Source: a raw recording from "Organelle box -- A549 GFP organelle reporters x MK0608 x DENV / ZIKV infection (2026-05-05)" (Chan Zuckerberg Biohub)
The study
Live A549 human lung adenocarcinoma cells carrying one GFP organelle marker and one mCherry virus reporter are filmed with or without dengue or Zika virus, and with MK-0608 (an inhibitor of viral genome replication) or its solvent DMSO.

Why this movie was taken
It is one of 16 fields of well F2, uninfected with DMSO, the vehicle control for wells given MK-0608 or Zika virus. The field was not chosen for what it shows. Top left: GFP-TOMM20 (mitochondrial outer membrane), maximum projection that may not span the whole cell depth. Top right: label-free phase, one plane. Bottom left: mCherry pAL17, a Zika translocation sensor; from general knowledge, such sensors are anchored in the endoplasmic reticulum and move into the nucleus once cut by the viral protease. Bottom right: merge, GFP green, mCherry magenta. Spinning-disk confocal, 0.353 µm per pixel. Only 4 frames, at 0, 6, 12 and 18 h after the first; cells can move, divide or detach unseen between them. Display contrast is fixed with gamma 0.7, bright parts can saturate, and bleaching, drift and focus are uncorrected. Fields of one well may overlap and are not independent replicates.

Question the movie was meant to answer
Without virus or drug, how do the mitochondria, the sensor's distribution and the cells themselves look over 18 h, and does anything change?

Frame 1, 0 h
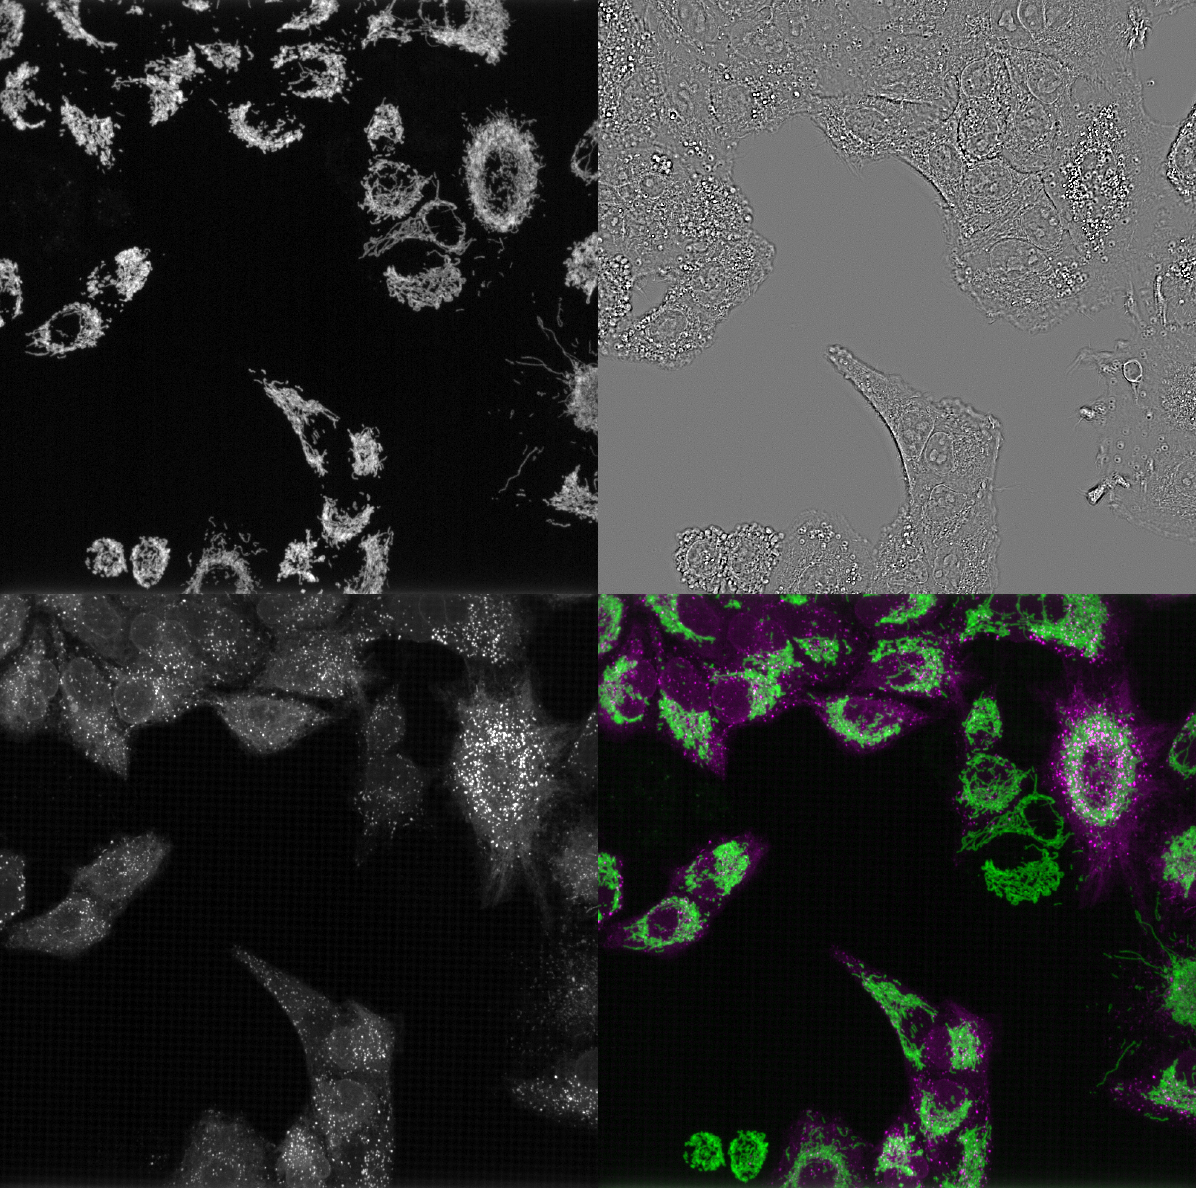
These A549 cells are an uninfected baseline, growing as spread epithelial islands with open substrate between them. TOMM20 marks the outer membrane of mitochondria, which fuse, divide and travel along microtubules. In most labelled cells they form dense thread networks around or to one side of the nucleus, and a few long tubules reach into the thin periphery of a broad cell at the right, with no general fragmentation.

The pAL17 sensor should stay anchored in the ER until a Zika protease cuts it, freeing mCherry to enter nuclei. With no virus here, the test is whether its distribution, the mitochondria and the cells stay stable in solvent alone. The sensor now gives a diffuse cell-body haze plus bright puncta, most abundant in one large cell whose mitochondria ring the nucleus and which is packed with granules in phase. Such puncta are probably mCherry persisting in lysosomes, though sensor aggregates are possible. Several nuclei carry about as much haze as their cytoplasm, so weak nuclear signal alone cannot indicate cleavage.

Expression is mosaic: some cells have mitochondrial label but almost no sensor, and granular cells at the left island's edge show little of either. Two compact, granular cells sit side by side at the lower left, perhaps recent daughters or poorly spread cells.

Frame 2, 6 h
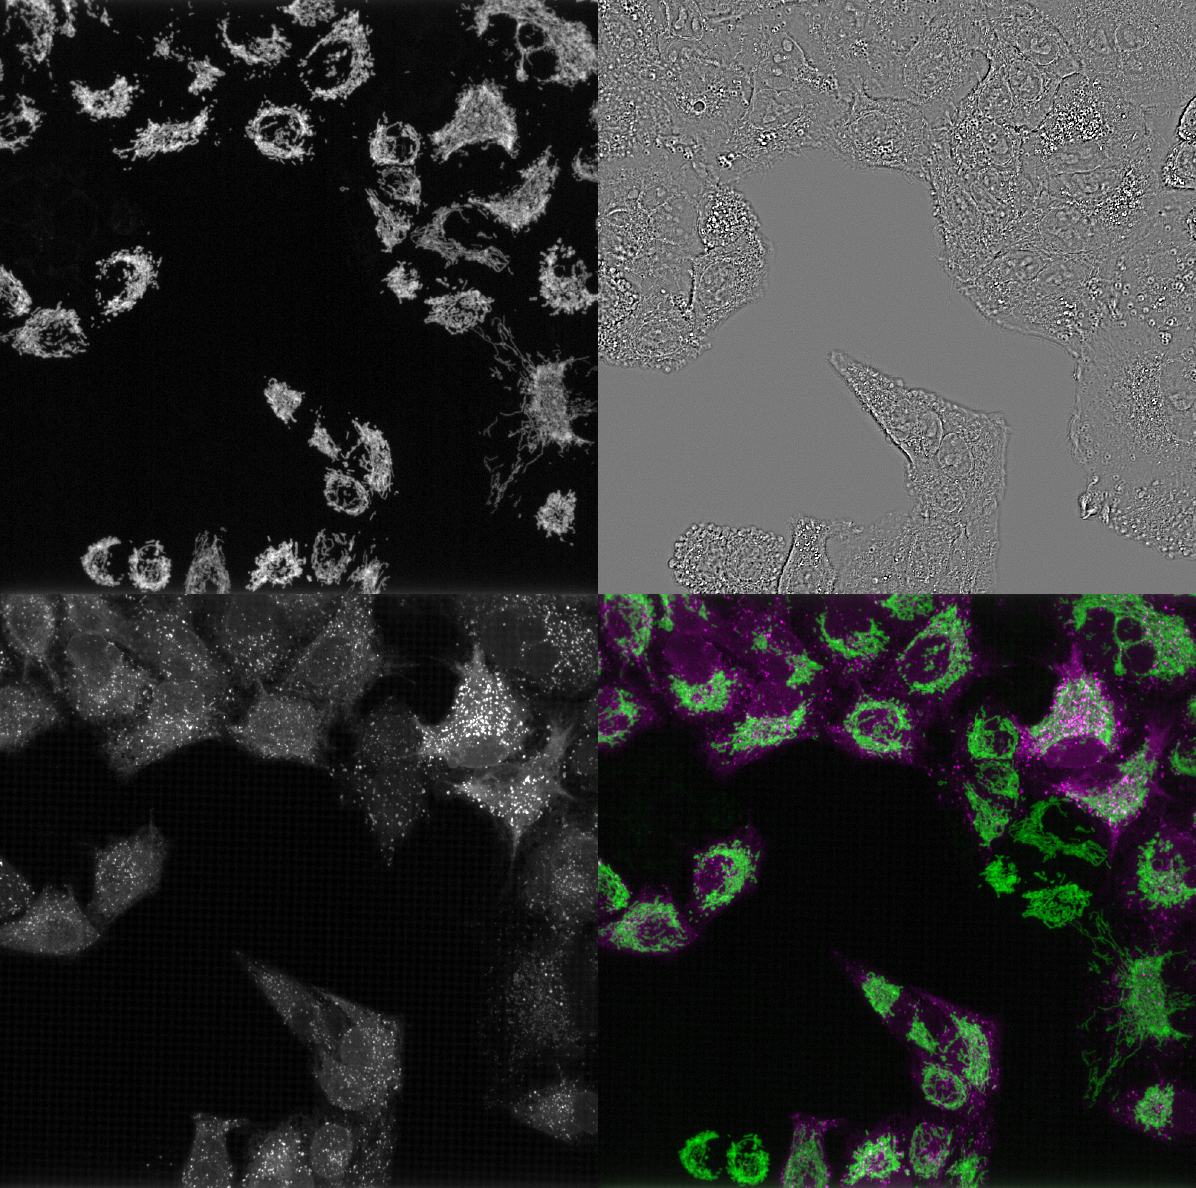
These uninfected cells keep moving, spreading and probably dividing in solvent. Where one large, puncta-rich cell had stood, two smaller cells now lie with nuclei facing each other and mitochondria on their outer sides. Both carry dense bright puncta and granules, so they are most likely daughters that shared the mother's mitochondria and mCherry-loaded compartments; mitosis itself went unseen. Their nuclei hold a smooth haze, as several did at 0 h, which is not evidence of cleavage. The sensor-dim cell at the tip of the central wedge has probably divided too: two pale nuclei and two mitochondrial clusters replace its one nucleus and single stretched network.

The upper-right island and the broad cell beside it have filled the notch between them, probably by crawling and spreading. That broad cell still sends long TOMM20-labelled tubules outward, and its neighbours keep thread networks without general fragmentation.

The two compact cells at the lower left have smoothed into one patch, but their visible footprint has grown only about 6%. They have pressed together and flattened slightly, which argues against dying; whether they are sisters remains open.

Two cells do the reverse: a broad cell at the lower edge has drawn into a narrow column, and the granular cell at the left island's edge has contracted.

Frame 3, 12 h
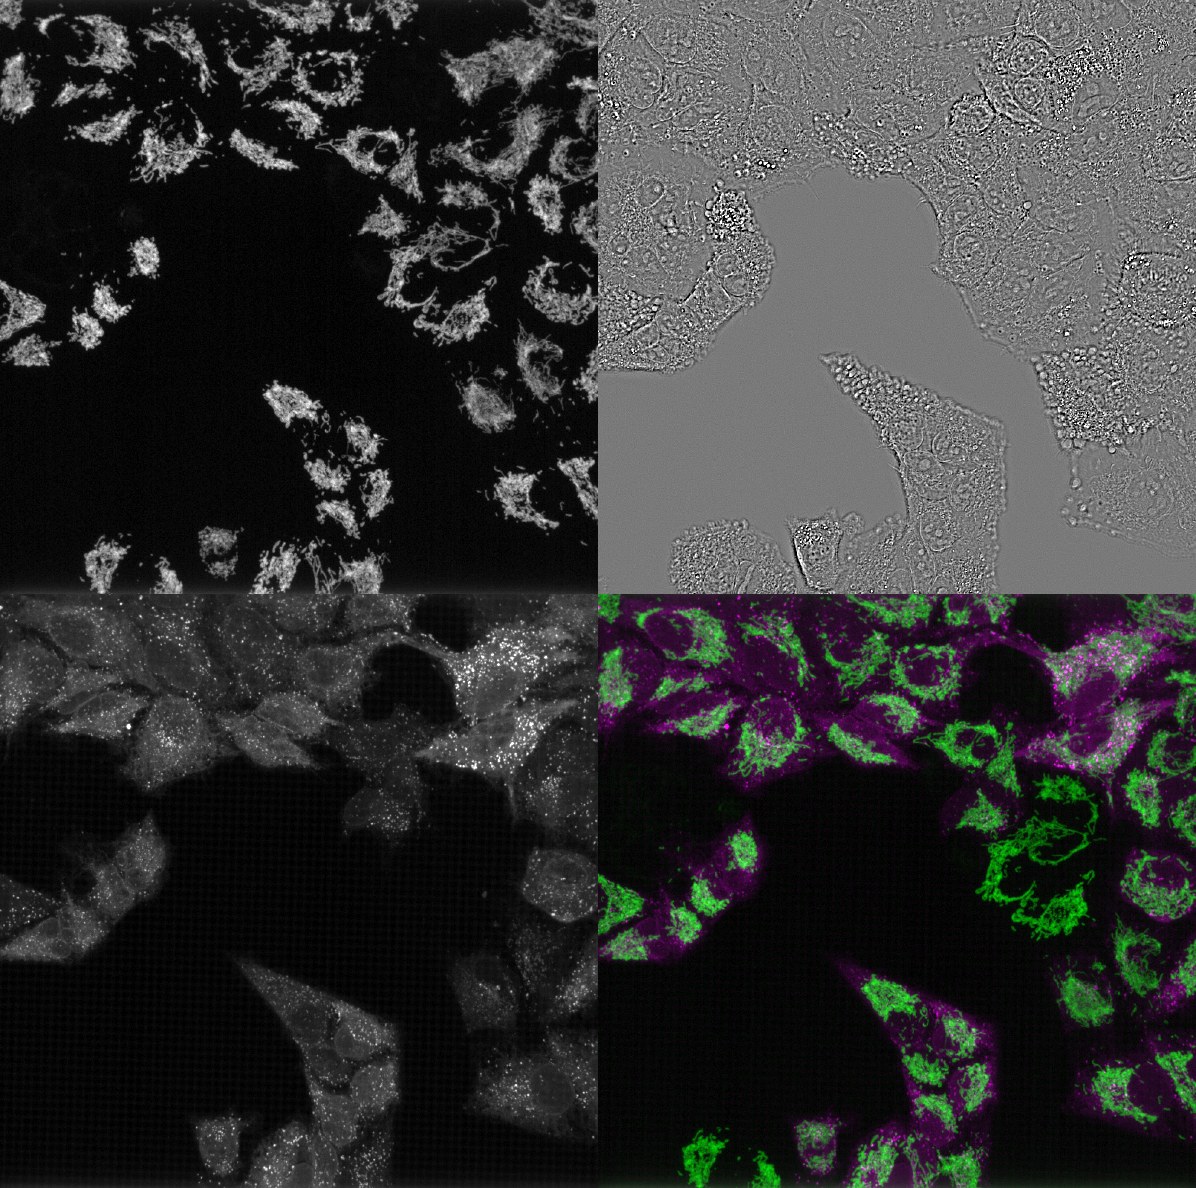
These uninfected cells keep growing in solvent, and several have probably divided. Along the left island's edge, two labelled cells at 6 h have given way to four small cells, arranged as two pairs with nuclei pressed together and compact mitochondrial clumps on the outer sides, which fits two divisions, although mitosis was again missed. At the upper island's margin, two narrow cells lying side by side replace one rounder cell, another probable division. Where the broad right-hand cell had sent out long tubules, two smaller cells now hold similarly dim TOMM20 networks and the same fine sensor speckle. They are probably its daughters, though retraction and a neighbour moving in could look the same.

Newly divided cells would have less room for outstretched mitochondria, so this compaction need not be stress. TOMM20 clumps are more numerous and smaller than at 6 h, yet cover much the same share of the cell layer, as expected if mitochondria are shared out rather than lost. Sensor-poor cells nearby still carry long, curved tubules.

The lower-edge cell, already narrow at 6 h, is now smaller and rounder, from retraction or approaching mitosis. The granular cell at the left island's edge keeps shrinking.

The puncta-rich pair stays loaded, and no nuclei clearly gain mCherry over their cytoplasm, so there is no sign of sensor cleavage.

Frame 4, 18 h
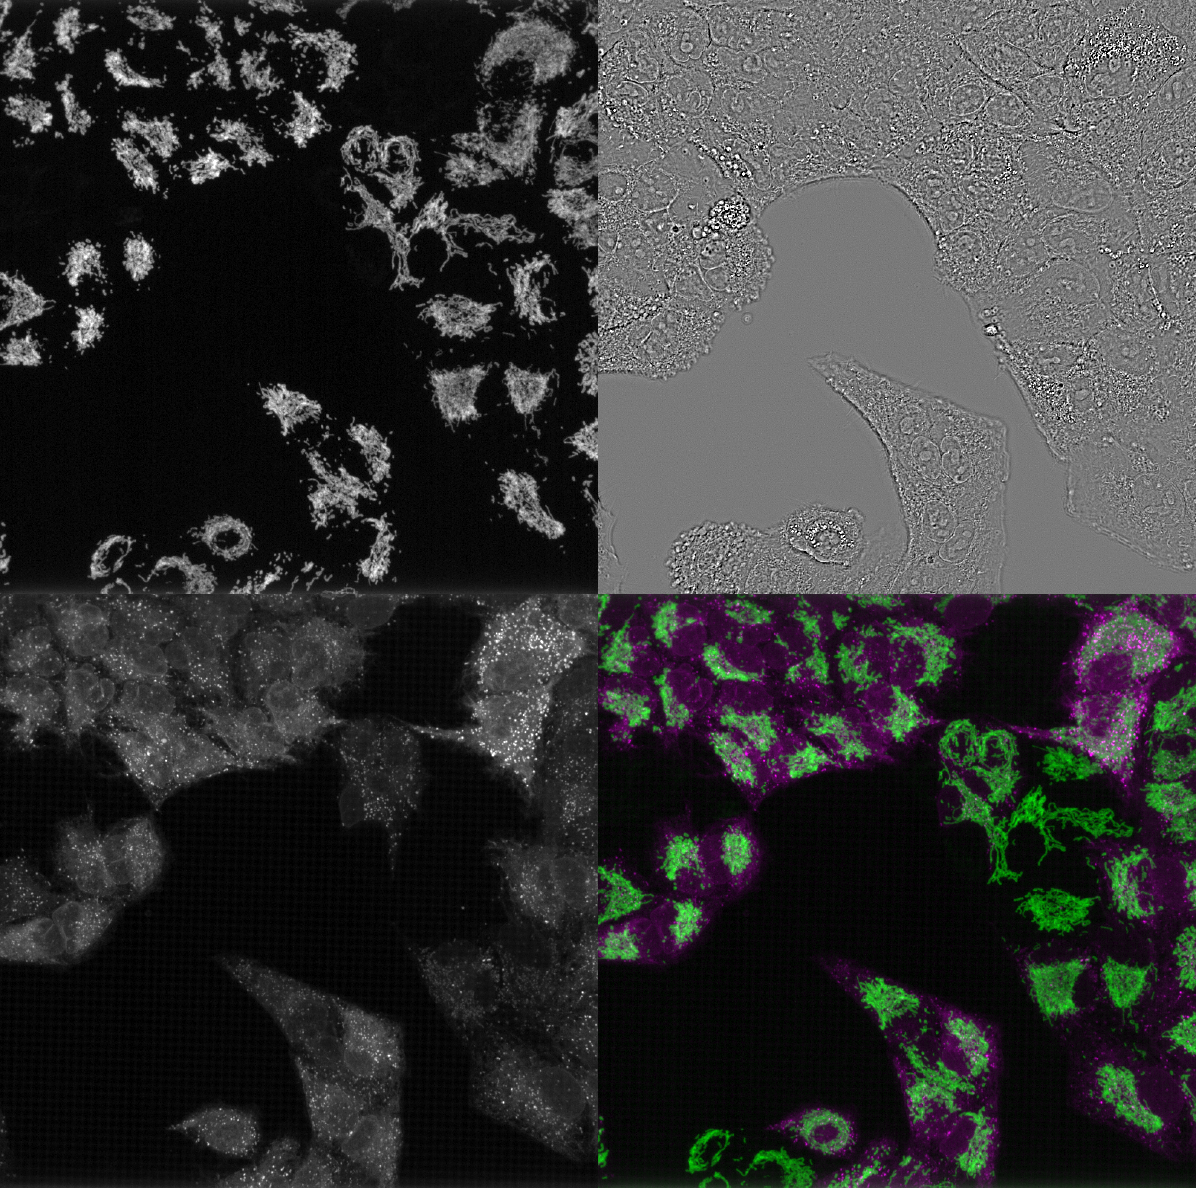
These uninfected cells are still rearranging and crowding in solvent, with no sign of decline across the field. The contracted cell at the lower edge remains single, its mitochondria ringing one nucleus. It has shifted off the frame edge and spread only slightly, staying compact and granular, so lasting retraction fits better than the approach to mitosis suggested at 12 h. The upper-left island now holds smaller, closer-packed mitochondrial networks, consistent with division or crowding, while its concave margin has become smooth and advanced only about 4 µm.

In the central wedge, mitochondrial clusters have partly merged into longer, overlapping ones, but about five nuclei remain, as at 12 h. Cluster counts are therefore a weak guide to cell number there.

Sensor-poor cells still extend long, branching tubules, so mitochondria are being reshaped without general fragmentation. The strongly granular cell at the left island's edge has shrunk by roughly half since 12 h into a small, round body with beads beside it, possibly dying; this continues a contraction already under way in earlier frames.

The puncta-rich pair remains loaded, and no nuclei clearly gain mCherry over their cytoplasm: over 18 h, cells move and reshape, but the sensor shows no cleavage-like shift.

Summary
A549 cells spread and crawl as cohesive epithelial islands while their mitochondria are carried and remodelled by microtubules, fusion and fission. At 0 h, TOMM20 shows mostly perinuclear thread networks, with long tubules in a broad right-hand cell. The ER-anchored pAL17 sensor gives a haze plus bright puncta, probably lysosomal mCherry. By 6 h, two puncta-rich cells occupy the place of one large mother-like cell, the pale cell at the central wedge's tip has probably divided, the notch beside the broad cell has filled, and two compact granular cells have smoothed together with little growth in footprint. By 12 h, four small cells lie where two labelled cells had been at the left island's edge, and two with compact networks replace the broad cell; division is likely, but no mitosis was caught. One cell at the lower edge contracts by 6 h, is smallest at 12 h and stays compact at 18 h. One granular edge cell shrinks in every interval, to about 30% of its first outline, and may be dying. Open substrate falls from about 35% to 25% of the field. No general mitochondrial fragmentation appears.

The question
Partly answered. All four frames show threadlike or compact perinuclear mitochondria without general fragmentation, and a cytoplasmic, punctate sensor with no clear nuclear gain. The ratio of bright smooth bodies to their surroundings stays near 1.6 to 1.7 throughout; in a Zika-infected field in the same solvent it rises from about 1.9 to 4.0, with plainly bright nuclei by 12 h, so a shift of that size would have been seen here. What changes is the cells: they move, spread, crowd and probably divide, and TOMM20 clumps become smaller and more numerous at 12 and 18 h while covering much the same share of the cell layer. Two other fields of this well also lack general fragmentation, but their clumps end no smaller than they began, so the compaction belongs to this field's divisions and crowding rather than to the whole well. The baseline is limited by nuclear haze already present at 0 h, uneven expression and unseen events within each six-hour gap. A brief or slight sensor shift could be missed, and a DMSO effect cannot be excluded without an untreated comparison.

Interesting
The probable daughters of the puncta-rich cell both stay heavily loaded from 6 to 18 h. Long-lived compartments may be shared at division, keeping mCherry load a family trait; mCherry is known to stay fluorescent in lysosomes (PMC3931630). The persistence is clear; lineage and compartment are moderately likely. Frequent imaging with a lysosomal dye would test both.

Some sensor-poor cells near the upper-right island keep long, branching mitochondria, notably at 12 and 18 h, when many sensor-bearing neighbours look compact. Cell spreading or clonal variation probably explains this better than sensor expression: the two compact cells at the lower left lack sensor yet begin with dense perinuclear networks, and in another field of this well a broad, puncta-rich cell sends out long tubules. Confidence is low. Network length could be compared with sensor level at matched cell area.

The central wedge keeps nearly the same tip and outer corner throughout, although its interior cells rearrange and open substrate lies beside it. Its free edges may be held by stable adhesions and contractile actin, as in some other epithelia. The stability is clear, the mechanism speculative; actin and paxillin imaging with mild myosin inhibition would test it.

